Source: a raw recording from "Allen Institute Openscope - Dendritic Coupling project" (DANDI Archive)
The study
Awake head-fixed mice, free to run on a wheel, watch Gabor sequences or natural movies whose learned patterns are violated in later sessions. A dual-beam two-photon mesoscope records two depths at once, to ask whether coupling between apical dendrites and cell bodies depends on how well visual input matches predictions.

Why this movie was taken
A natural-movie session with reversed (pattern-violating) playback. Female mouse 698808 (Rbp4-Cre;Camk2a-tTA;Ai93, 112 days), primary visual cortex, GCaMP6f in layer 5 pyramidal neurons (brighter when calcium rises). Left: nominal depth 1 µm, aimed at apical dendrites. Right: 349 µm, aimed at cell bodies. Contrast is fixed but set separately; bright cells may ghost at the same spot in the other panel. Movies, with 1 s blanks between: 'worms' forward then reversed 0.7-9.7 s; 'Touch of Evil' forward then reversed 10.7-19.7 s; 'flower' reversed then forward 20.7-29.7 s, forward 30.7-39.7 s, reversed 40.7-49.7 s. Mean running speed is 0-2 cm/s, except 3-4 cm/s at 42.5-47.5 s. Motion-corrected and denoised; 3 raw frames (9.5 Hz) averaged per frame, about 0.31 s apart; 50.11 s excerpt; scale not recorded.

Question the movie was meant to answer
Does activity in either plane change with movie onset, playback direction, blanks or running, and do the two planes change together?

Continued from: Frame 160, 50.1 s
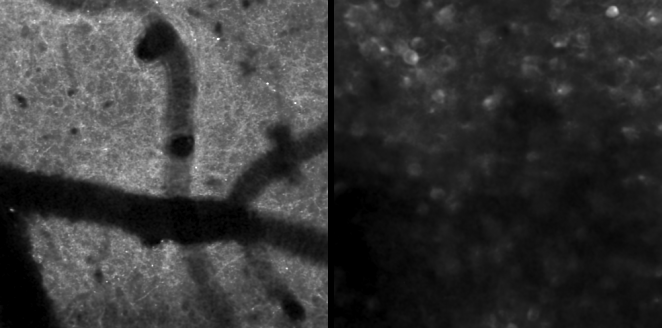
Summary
Layer 5 pyramidal neurons receive input on dendrites near the soma and on tufts in layer 1; spikes can link these compartments. Here the population works in brief, sparse bouts over a weak, shared background. From quiet at 0.0 s, small groups of cells and branches lit up, mostly dimmed within about a second, and gave way to others. Tufts became active about 0.6-1.0 s after every movie start (1.3, 11.7, 21.4, 31.5 and 41.6 s). With each start the diffuse signal between cells rose a few percent in both planes, and it fell to a minimum in each blank; vessel lumens did not follow, so stray screen light is unlikely. Tuft episodes also arose mid-movie, at 5.7, 16.1-17.3, 23.0-23.9, 28.4-29.0, 35.6-35.9, 37.2, 39.4-39.7 and 46.6 s, and the widest (5.7, 28.7, 35.9 s) exceeded every onset episode. Whole branches filling within one or two frames probably reflects dendritic or back-propagating spikes. Between episodes, somata often fired under a nearly silent felt (7.9, 26.5, 38.4 and 48.8 s). Somata often stayed bright longer than tufts, through continued spiking, slower calcium clearance or both.

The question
Partly. Onset and blanks show the clearest association: diffuse signal rose and fell in both planes, and tufts followed all five starts, three forward and two reversed. Chance or scene content may contribute, since tufts were also active about 5 s into every movie. In a session eight days later the same mouse showed no such lock: tufts were active before one start and most strongly at a movie's end, running into the blank. Direction shows no reliable effect: events followed two presumed reversals (5.7 and 16.1 s), the rise near a third (25.2 s) began before it, and one at 35.6 s came at a similar delay during uninterrupted forward playback. Branches were mostly unlit in blanks, except at 39.7-40.0 s, with occasional somatic firing; decline often began earlier. Slow running gave no general rise (43.8 s), from one weak bout. The diffuse signals move together closely (correlation about 0.8), but individual branches and somata coincide only at times (28.7, 35.6 s) and part at others (6.6, 38.4 s). Untraced dendrites leave cell-level coupling unresolved.

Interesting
First, particular branch groups return with particular somata: one group with a shaded-half soma at 12.0, 23.6 and 29.0 s, in three separate episodes; another at 16.1 and 17.3 s; a third with a field-edge soma at 41.6 and 46.6 s. They may belong to one cell or to cells sharing input. Confidence is high for the recurrence and low for the cause. Tracing branches to somata in a volume stack and correlating full-length traces over repeated movies would test it.

Second, certain somata fire strongly without visible tuft activity. In mouse V1, at least 40% of somatic transients weaken toward the tuft, probably when firing is too slow to trigger dendritic spikes (PMC6974354); inhibition of the apical dendrite or tufts out of view could also explain it. Confidence is moderate for the mismatch and low for the mechanism. Single-cell labelling imaged from soma to tuft, with silencing of somatostatin interneurons, could separate these.

Third, many branches light together while few somata flare (5.7, 28.7 s). A few large tufts, parent cells outside the field or plane, or tuft-restricted spikes could explain this. Because almost all tuft transients in that study also appeared nearer the soma, missing parent cells seem likelier than tuft-restricted spikes. Volumetric imaging with sparse labelling would count the parent cells, and suppressing feedback axons would test whether top-down input is needed.

